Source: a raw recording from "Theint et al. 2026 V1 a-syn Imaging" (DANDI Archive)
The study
Lewy body dementias involve alpha-synuclein aggregates in cortical neurons and impaired visual perception. The authors injected primary visual cortex (V1) of Thy1-jRGECO1a mice with alpha-synuclein pre-formed fibrils, which seed aggregates, or a control solution, then imaged the awake mice through a cranial window over the following months.

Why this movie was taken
It is one of many recordings collected to compare spontaneous and visually evoked activity between groups and over time. The head-fixed mouse faces a black screen, 5 months after injection; the file does not say which injection it got. Two-photon imaging, upper layers of V1, depth not given. jRGECO1a brightens in neurons and their processes when they fire; it does not report aggregates. Left: fluorescence, fixed contrast. Right: dF/F of the same field against each pixel's 30th percentile in this clip, black 0% to white +60%; faint flickering grain is photon noise. The clip is 59.6 s of a longer recording (raw frames 443-1042 of 3000, 10 Hz), 4 frames averaged, about 0.4 s per frame, so fast events are blurred. Pixels 1.1 µm. Frames were rigidly aligned; motion in depth and bleaching are uncorrected. The picture may be rotated or mirrored.

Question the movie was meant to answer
Which cells or processes, if any, change brightness without a visual stimulus, when, and how often?

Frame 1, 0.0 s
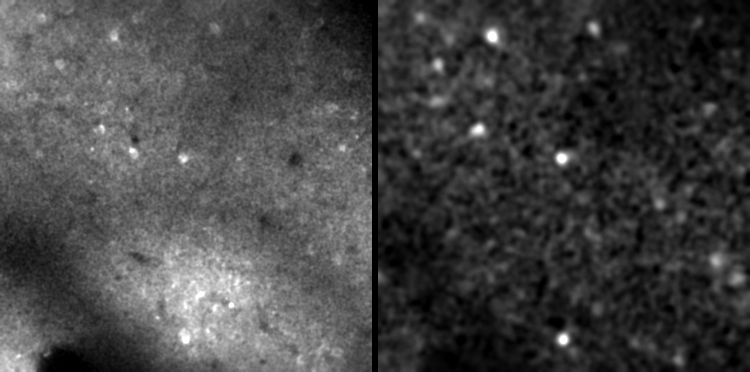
This is a sheet of awake mouse V1, about 0.4 mm across, in which excitatory neurons, mainly pyramidal cells, carry jRGECO1a under the Thy1 promoter. When such a neuron spikes, voltage-gated channels admit calcium, the indicator binds it and brightens, and the signal fades quickly once spiking stops; in anaesthetized Thy1-jRGECO1a mice, V1 responses halve in 0.11-0.18 s (PMC6181368). Somata show as spots about 10 µm wide in a diffuse haze of dendrites and axons; blood vessels, which lack indicator and absorb light, probably cast the broad dark bands and small dark holes. With only a black screen to see, firing should come mostly from recurrent cortical and thalamic input and from behavioural state. The study asks whether seeded alpha-synuclein alters that activity, but this mouse's injection is unknown and aggregates are invisible here.

At the start, four scattered, soma-sized spots are well above their own baselines and several others are weakly raised, so these neurons have probably just fired or are firing. The neuropil is also about 7% brighter than its typical level in the clip. A bright cell beside a dark hole, between two of the active neurons, rises much less than they do, so it is bright mainly at baseline. High expression, steadily raised calcium, or unresponsive jRGECO1a stored in lysosomes, known in this indicator (PMC4846379), could explain that.

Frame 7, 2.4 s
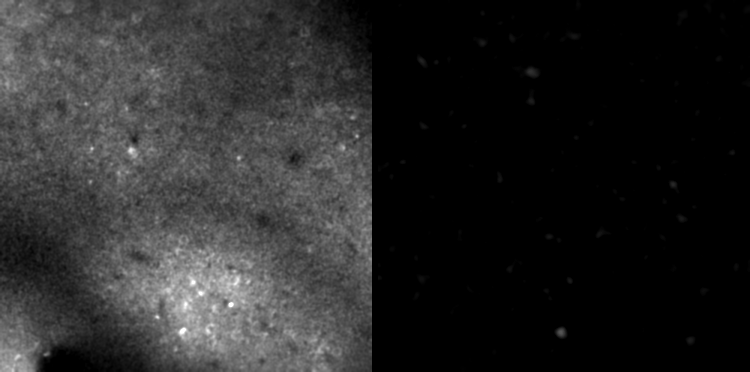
Small, changing sets of neurons fire in brief bursts. Two of the four initially active cells lose most of their signal within 0.4 s and a third loses nearly half, fitting calcium clearance after spiking stops. The fourth, the central neuron, is as bright at 0.4 s as at the start and then halves, so it kept firing a little longer. A neuron at the right edge of the field fires from 0.4 to 1.2 s. At 1.2 s, two other neurons fire strongly while the neuropil rises about 12% above its typical level, and more cells join by 1.6 s, including the right-hand neighbour of the steadily bright cell. This looks like a shared burst of input, probably recurrent or driven by a change in behavioural state. In the bright lower region, a neuron touching the one active at the start rises at 1.6 s and peaks at 2.0 s.

At 2.4 s the whole field falls below baseline, by a fairly even 8-11%. The somata, dark holes and compact bright spots keep their places and contrast, so a focus shift or dimmer excitation is unlikely. The diffuse haze itself dims and almost no soma is active, which fits axons and dendrites falling quiet together.

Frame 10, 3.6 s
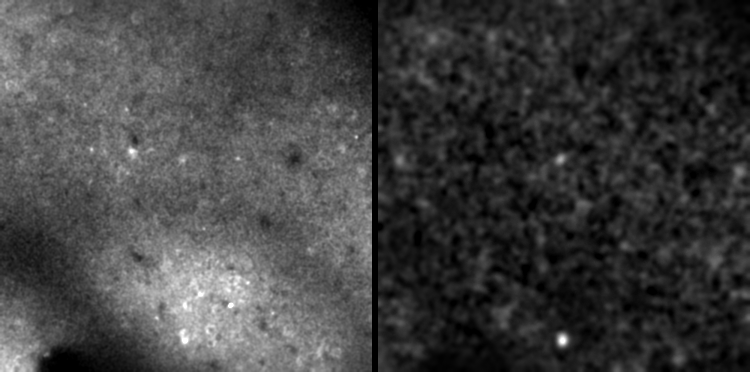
The neuropil recovers over about 0.8 s and passes baseline, and sparse, taking-turns firing becomes visible again. Recovery is uneven: at 2.8 s the lower part of the field is still about 7% low while the upper part is nearly back. Fine structure stays sharp in both parts, so this looks like input returning to the upper field first rather than tissue settling back into focus.

Different neurons stand out in successive frames. One near the upper edge of the field fires at 2.8 s and is gone by 3.2 s, when two others rise and largely fade by 3.6 s, fitting brief bursts of a few spikes. At 3.6 s the central neuron, one of the four active at the start, is weakly raised again, and a neuron in the bright lower region fires most strongly. That second cell is also one of the initial four; it touches the neighbour still raised at 2.4 s but is a separate soma. The neuropil rises only faintly, so no shared burst accompanies these cells.

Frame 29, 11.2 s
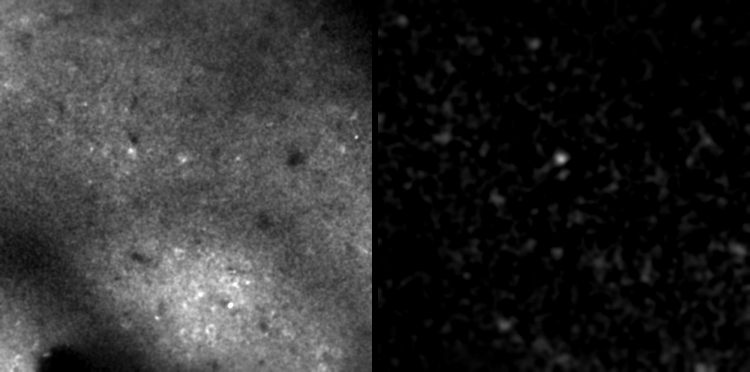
Scattered neurons keep taking turns, but the whole sheet also takes part in three shared rises. At 4.4 and again at 5.6 s the neuropil climbs about 11% across nearly the whole field while different small sets of somata fire, probably through shared recurrent or state-related input. A weaker rise at 8.4 s comes with several active cells in the bright lower region.

Between these, firing is sparse. The neuron that was strongest at 3.6 s has faded by 4.8 s, when its touching neighbour is weakly raised. An upper-left neuron fires at 5.2-5.6 s, and a cell near the upper edge, active at the start, at 5.6-6.0 s. By 7.2 s others are active, including a cell about 27 µm to the left of the steadily bright cell. Two more are strong at 10.0 s, one of them since 9.6 s, each ringing a darker nucleus as expected for a cytoplasmic indicator.

The central neuron is the exception. It rises strongly at 7.6-8.0, 9.2-10.0 and 10.8-11.2 s without quite reaching baseline between, so it probably fires repeated bursts.

At 11.2 s the neuropil dims by about 4% with the image still sharp, fitting quieter local input.

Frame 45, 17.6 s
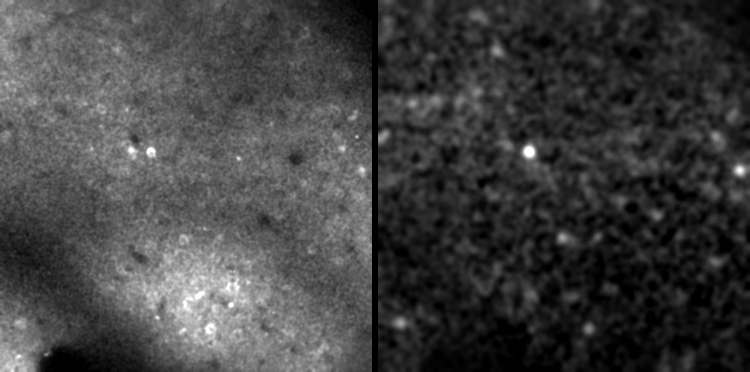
Different neurons keep taking turns firing, until the tissue visibly moves. The central neuron, active at 11.2-11.6 s, declines to near baseline by 12.4 s. At 13.2 s, one neuron near the left edge and another in the bright lower region are strongly raised, and the latter's neighbour follows at 13.6 s.

At 14.4 s a soma about 55 µm from the central neuron fires strongly with at least three others towards the right and lower right, while the image is only slightly soft. By 14.8-15.2 s somata, dark holes and the steadily bright cell all smear together, fine structure falling to about half its usual contrast, so the brain has moved in depth, sideways or both. Overall brightness hardly changes. The cells firing just before suggest a body movement that also excites cortex, but behaviour was not recorded. Structure is mostly back at 15.6 s and normal at 16.4 s; the same soma and the right-edge neuron are strong at 15.6 s, and the soma stays so at 16.0 s, so it probably fired through or around the movement.

At 17.6 s the image is sharp and two signals are convincing: the right-hand neighbour of the steady cell, ringing a darker nucleus, and the right-edge neuron again. Neuropil rises about 6%, mainly in the upper field.

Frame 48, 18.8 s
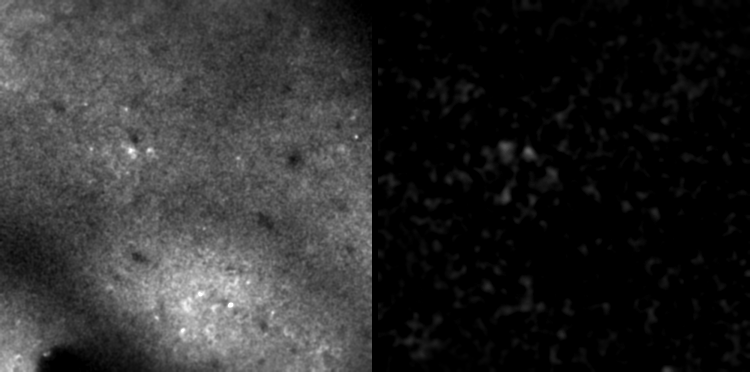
One neuron, the right-hand neighbour of the steadily bright cell, stays strongly active from 17.6 to 18.4 s. Because calcium would already be clearing after a single brief burst, it probably kept spiking over this time. The right-edge neuron has faded by 18.0 s, more like a short burst. Several somata in the central and lower field are weakly raised at 18.0 s, and another rises modestly below the steady cell at 18.4 s, so activity stays sparse.

The neuropil then quietens. Dimming begins on the right and lower side at 18.4 s and covers nearly the whole field by 18.8 s, but only to about 5% below its typical level. Somata, dark holes and the steady cell keep their contrast, unlike during the movement near 15 s, so this is probably a real, shallow drop in the activity of axons and dendrites. The active neighbour loses over half its signal by 18.8 s, which this indicator can do within 0.4 s once spiking stops.

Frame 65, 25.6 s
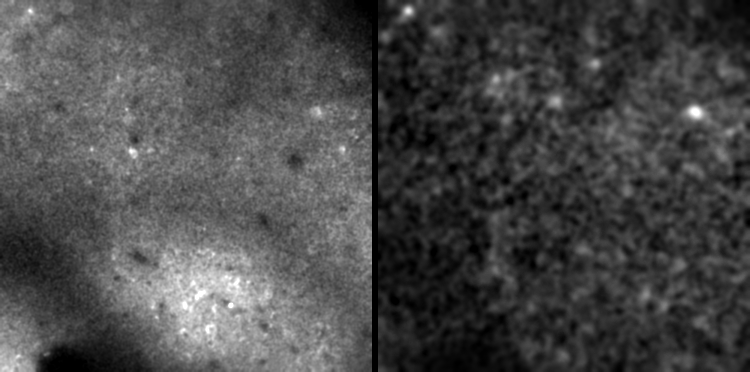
The sheet wavers between slightly quiet and typical levels for about 3 s, then builds to a shared rise. The neuropil is about 5% low at 20.0-20.4 s and near typical at 19.6 and 20.8-21.6 s. The steadily bright cell is dim at about 20-21 s and restored by 22.4 s while other fine structure stays sharp, so its own calcium may have fallen, although a small local movement cannot be excluded.

Neurons again take turns. The soma that fired around the movement near 15 s is active from 22.0 s, strongest at 22.8-23.2 s, weak at 23.6-24.4 s, then raised again at 24.8 s, fitting a run of spikes followed by a second burst. A neuron to its right is active from 22.8 s, strongest at 24.0 s and still raised at 24.4 s, so it probably fired for longer or again.

The neuropil climbs from 25.2 to 25.6 s, to about 9% above its typical level and most in the upper right. One neuron there and one at the upper left corner are strongly active, with several weaker ones across the upper field. Shared recurrent or state-related input is the likeliest cause, since the image stays in focus.

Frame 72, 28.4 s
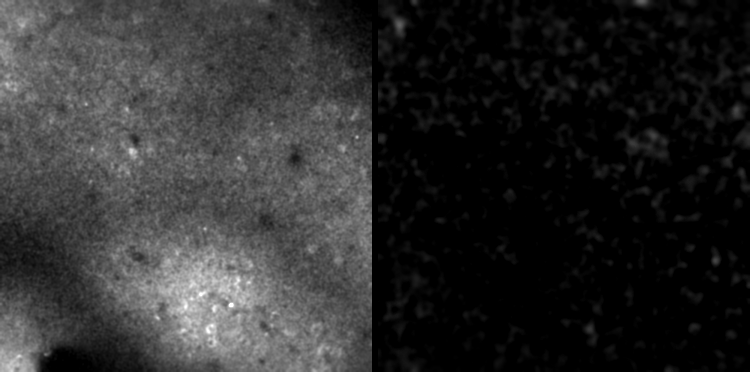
Neurons keep firing in turn, with one local burst, before the whole sheet falls quiet. The broad neuropil rise at 25.6 s has largely subsided by 26.0 s. The strong upper-right neuron outlasts it, peaking at 26.0 s as another cell below it rises, and both are weak or gone by 26.4 s, a pace this indicator allows once spiking stops.

At 26.8 s the right-edge neuron fires with several close neighbours and the haze around them brightens too, a compact burst of cells and processes that probably share input. Two of these cells are still strong at 27.2 s, when the steadily bright cell's right-hand neighbour also becomes active. By 27.6 s the pair has faded and a different neuron, about 20 µm inward, is bright, along with one in the lower right. The image has not shifted, so this is turnover between neighbours. Most signals are weak by 28.0 s.

At 28.4 s the neuropil drops below baseline, most in the lower and central parts, and the steady cell dims too. Other fine structure stays as sharp as before, so shared quietening of local activity is more likely than a focus shift.

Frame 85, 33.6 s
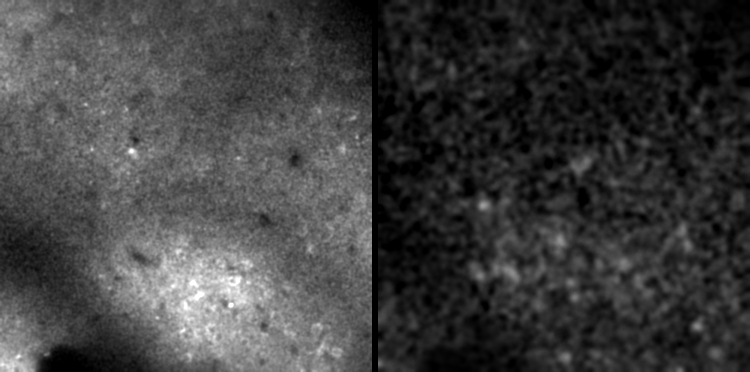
The network falls nearly silent, fires together, and falls silent again. The neuropil sinks to about 13% below its typical level by 29.6 s, with hardly a soma active. At 30.0 s it is back slightly above typical and roughly ten scattered somata are raised, including two in the upper left, the steadily bright cell's right-hand neighbour and a ringed cell in the lower right corner; several stay strong at 30.4 s. At 30.8-31.2 s the field is again about 11% low and nearly all of them have faded. Ringed somata, dark holes and compact bright spots keep their contrast in both troughs, so movement in depth is not the likely cause. The steady cell dims in both, perhaps because its own calcium falls with the network. The sequence resembles the alternation of quiet and active network states known in resting cortex, though without behaviour or field potentials that is a guess.

At 32.0 s one central neuron fires alone and is quiet by 32.8 s, when the field dims mildly by 5%. By 33.2-33.6 s the lower central neuropil and a few somata rise modestly, possibly from shared local input.

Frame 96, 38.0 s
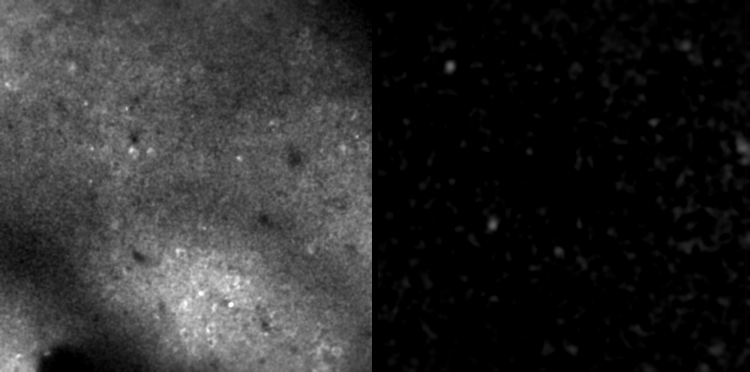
Firing passes from a loose local group to single neurons, and the sheet then quietens again. After a brief dimming at 34.0 s, about half a dozen somata in the bright lower region rise together at 34.4 s while the upper field stays quiet, apart from one upper-left neuron. The same region's neuropil rose at 33.2-33.6 s, so shared recurrent input is plausible. By 35.2 s most of the group has faded.

At 36.0 s two adjacent central cells rise. One then gives the interval's strongest signal at 36.4 s, clear in raw fluorescence too, while its neighbour fades. It has fallen by more than half at 36.8 s and is near baseline by 37.2 s, so it probably fired a brief, intense burst; its surroundings barely changed. A different pair left of centre is active at 37.2 s.

At 38.0 s nearly the whole field falls to about 6% below its typical level and the steadily bright cell dims. Fine structure elsewhere is unchanged, so lower neuropil activity is more likely than a focus shift. The upper-left neuron active at 34.4 s is raised again against this background, which suggests renewed firing.

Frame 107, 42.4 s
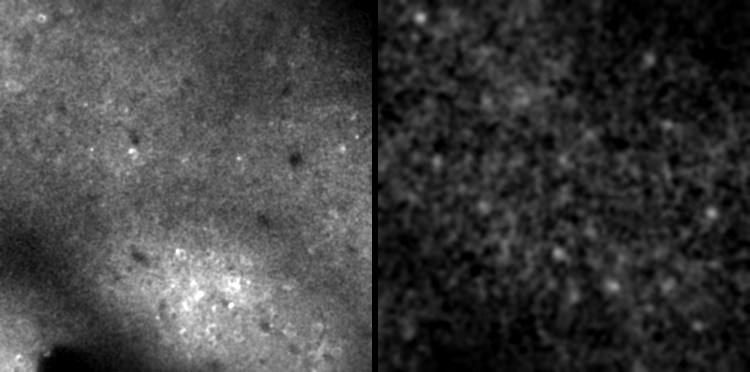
Neurons resume firing in turn as the neuropil recovers, and the interval ends with another broad, modest rise. At 38.8 s most of the field is still slightly low, the upper part especially, and the two somata that stood out at 38.0 s have faded; a few others in the bright lower region are weakly raised. By 39.6 s the steadily bright cell is restored. The right-edge neuron is then active at 39.6 and 40.0 s, joined at 40.0 s by one in the lower right; both are quiet by 40.8 s, fitting short bursts.

The central soma that fired intensely at 36.4 s is raised at 39.2-39.6 s, fades by 40.0 s and rises again at 41.6 s, suggesting renewed firing. The field is about 5% low at 41.2 s and recovering, with the image still in focus, so network activity is weak when it does so.

At 42.4 s the neuropil rises about 6%, mainly across the upper and central field, with several scattered somata, including a ringed one at upper left. Shared recurrent or state-related input is plausible, as at 25.6 s.

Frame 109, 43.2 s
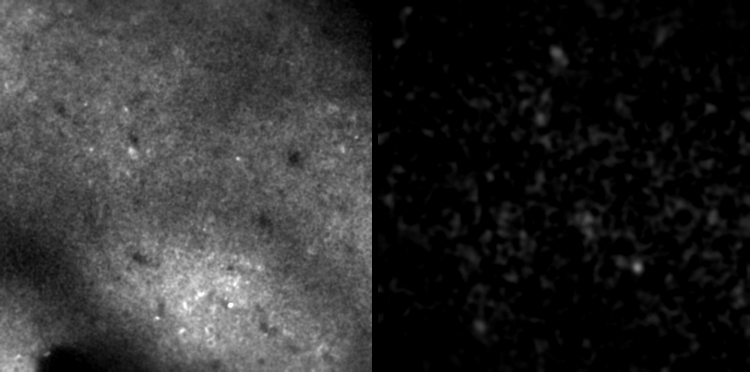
The broad rise ends quickly and the neuropil slips slightly below baseline. By 42.8 s it is back near its typical level and most raised somata have faded, while the steadily bright cell stays sharp; falling local input and rapid calcium clearance explain this. The ringed upper-left neuron is still raised at 42.8 s and a cell right beside it has joined it, so these two probably fired close together, perhaps through shared input.

At 43.2 s the field is about 4% below its typical level, fairly evenly. The steady cell is somewhat dim, but compact spots and dark holes keep their contrast, so this is a shallow lull in neuropil activity rather than a clear focus shift. The upper-left pair has nearly vanished, as expected within 0.4 s once spiking stops. A few other spots stand out, the strongest beside the bright lower region, and have probably just begun to fire, though their signals are weak.

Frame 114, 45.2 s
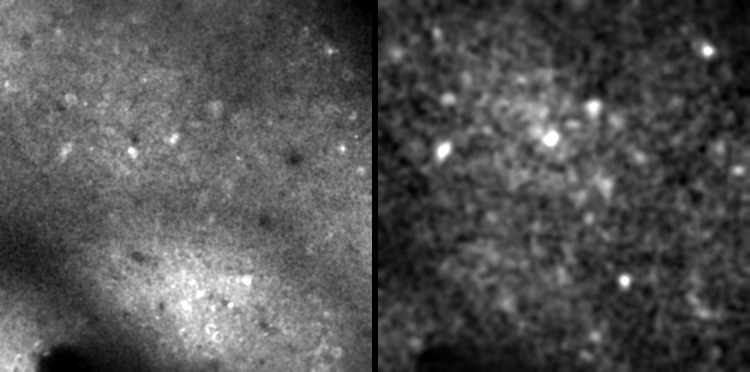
Local firing builds into the strongest shared burst so far. The lull of 43.2 s continues unchanged at 43.6 s, where the spots raised before are nearly gone, so those cells fired only briefly. The neuropil is back at its typical level by 44.0 s and close to it at 44.4-44.8 s.

During this, a short row of central somata rises at 44.4 s, led by the central neuron, which was already active at 44.0 s. Several remain raised at 44.8 s, probably through local recurrent input. The right-edge neuron is active from 44.4 s and peaks at 44.8 s, when a ringed lower-right cell also fires strongly.

At 45.2 s the neuropil jumps to about 14% above its typical level, 20% in the centre, and a dozen or more somata fire, five of them strongly. These include a cell about 45 µm to the right of the steadily bright cell and another about 70 µm to its left; the steady cell's immediate right-hand neighbour stays quiet. The lower-right cell has faded and the right-edge neuron has weakened, so the active set changed. Shared recurrent or state-related input is the likely driver.

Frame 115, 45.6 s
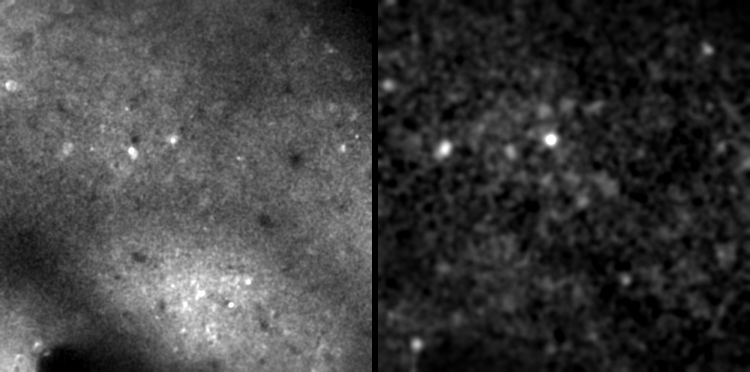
The shared burst loses about two thirds of its neuropil signal within 0.4 s, leaving a few neurons active. The haze stays about 5% above its typical level, most in the centre, so dendrites and axons there still hold calcium or are still receiving input. Three of the five strongly active somata lose half or more of their signal. The cell about 45 µm to the right of the steadily bright cell and the one to its left stay strongly raised, so they probably spiked longer or more intensely than the others.

Falling shared input followed by calcium clearance explains this pace, since jRGECO1a in such mice can halve in under 0.2 s. The image stays in focus, and the steady cell is itself moderately raised, so it is not entirely inactive. A ringed soma at the upper left edge and a cell near the lower left corner brighten as the rest dims, and have probably begun to fire.

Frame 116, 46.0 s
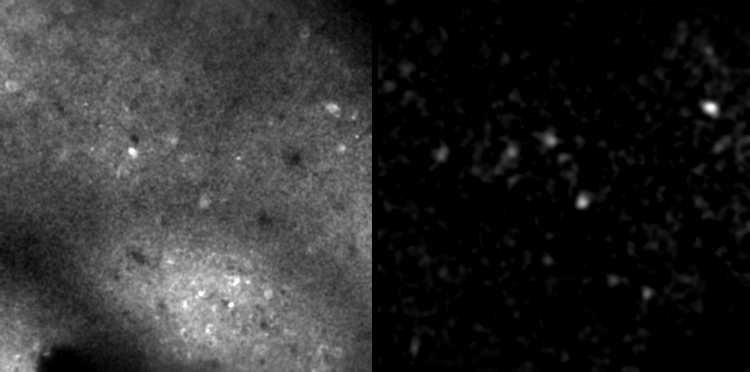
The sheet falls quiet within 0.4 s of the burst's tail, while two neurons become active against the trend. The neuropil is now about 5% below its typical level. The cell about 45 µm to the right of the steadily bright cell and the one to its left lose most of their signal but stay faintly raised, fitting calcium clearance once spiking stops.

The soma below the central neuron, only weakly raised at 45.6 s, now stands out in raw fluorescence too, and a neuron near the upper right edge becomes the strongest signal. Both probably fired after the shared burst. The cells near the upper left edge and lower left corner have largely faded, so their firing was brief.

The steady cell is clear and above its usual contrast, and fine structure across the field is unchanged, so the dimming is best read as quieter neuropil after the burst rather than loss of focus.

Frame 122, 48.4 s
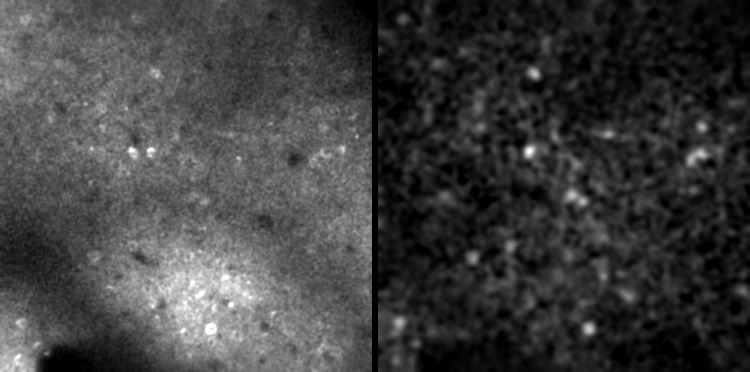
The sheet spends about 1.6 s quiet, then a modest shared rise begins. The upper-right neuron stays strong to 46.4 s while the soma below the central neuron fades, and both are nearly gone by 46.8 s, fitting clearance after short bursts. Most of the right and lower neuropil is then 6-8% below its typical level while the upper left recovers first; the steadily bright cell stays sharp, so the unevenness lies in local activity rather than in focus. The right-edge neuron, raised at 47.2 s, peaks at 47.6 s and has mostly faded by 48.0 s, so it probably fired briefly.

The steadily bright cell's right-hand neighbour climbs from 48.0 to 48.4 s, suggesting accumulating spikes. At 48.4 s the neuropil rises about 6% and more than ten scattered somata join, including a ringed cell in the bright lower region and a central pair, one of them the soma active at 46.0 s. A thin streak nearby may be an active dendrite or axon. Shared recurrent or state-related input is the likeliest cause.

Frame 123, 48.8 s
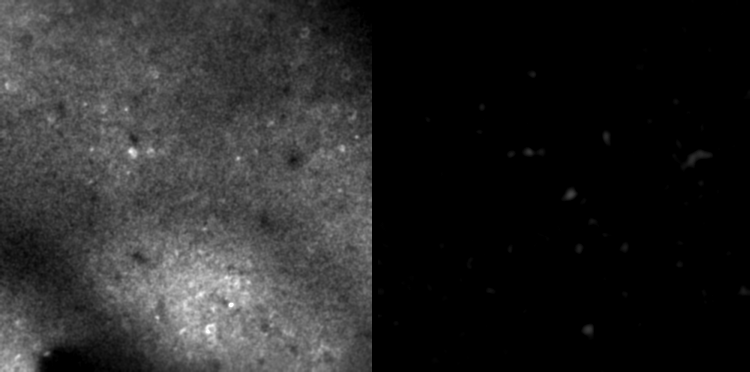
The shared rise is cut off within 0.4 s by a deep, field-wide fall to about 11% below the neuropil's typical level. The haze of axons and dendrites dims evenly while the ringed somata, dark holes and the steadily bright cell keep their contrast, so the tissue has not moved out of focus; a synchronous drop in firing and input is more likely. The indicator is quick enough: after the last visual response it halves within 0.2 s in such mice (PMC6181368).

The steady cell's right-hand neighbour drops from strong to faint, and one of the central pair nearly vanishes, fitting clearance once spiking stops. The other central soma, the curved group toward the right and the lower ringed cell remain weakly raised against the dip, so they probably still hold calcium from recent spikes. The thin streak is gone; it may have been a briefly active dendrite or axon, but one frame cannot establish that.

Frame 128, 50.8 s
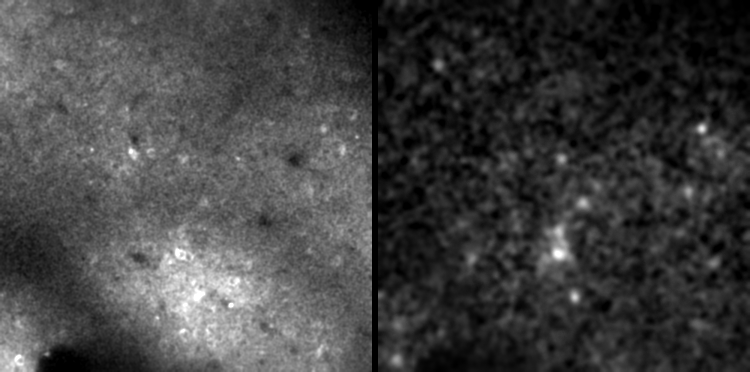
The sheet recovers from the 48.8 s dip, falls again, then ends with a local group of neurons firing together. By 49.2 s the neuropil is at its typical level, so the fall lasted only about 0.4 s, and the weakly raised somata from 48.8 s have largely faded. At 49.6 s the left-hand neighbour of the lower ringed soma fires strongly, its own ring clear in raw fluorescence. At 50.0 s the field drops about 12% and almost no soma is active. The steadily bright cell dims only slightly and other structures stay sharp, so a second collective lull is more likely than a depth shift.

The neuropil is back by 50.4 s. At 50.8 s a ringed neuron in the upper part of the bright lower region gives the strongest signal, within a halo of raised neuropil that may be active dendrites or axons. Several nearby cells and a right-side neuron join, while neuropil elsewhere rises only modestly, about 6% on average. Shared local recurrent input is therefore plausible.

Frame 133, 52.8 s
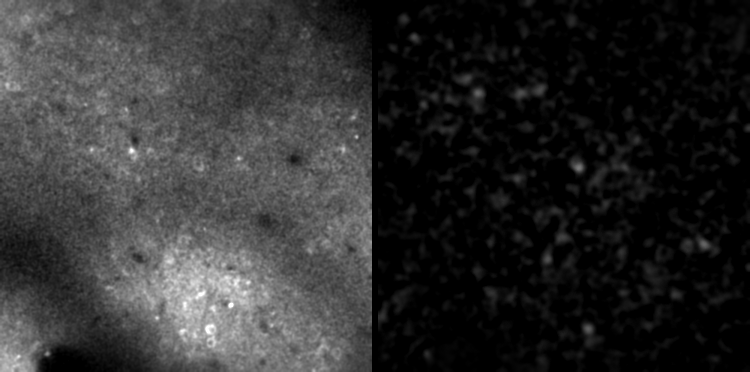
The local group switches off within 0.4 s, and after a quiet second a wider scatter of neurons rises briefly. At 51.2 s the upper-left neuropil falls about 5% while the lower right stays at its typical level. The strongest ringed neuron loses its signal, leaving a faint ring, as expected for this fast indicator once spiking stops; the field remains in focus. The soma below the central neuron stays faintly raised, then strengthens at 51.6 s, suggesting further spikes.

A central soma is raised at 51.6 s, is quiet at 52.0 s while a cell to its left is active, and is strong at 52.4 s, probably a second burst. It is joined then by several upper-left neurons and the upper of two stacked ringed somata in the bright region, with a neuropil rise of about 5%, so shared input is plausible.

By 52.8 s the field is about 3% below its typical level, with faint residual signal in some of these cells. The steadily bright cell and the stacked rings remain sharp, so quieter neuropil is the natural reading.

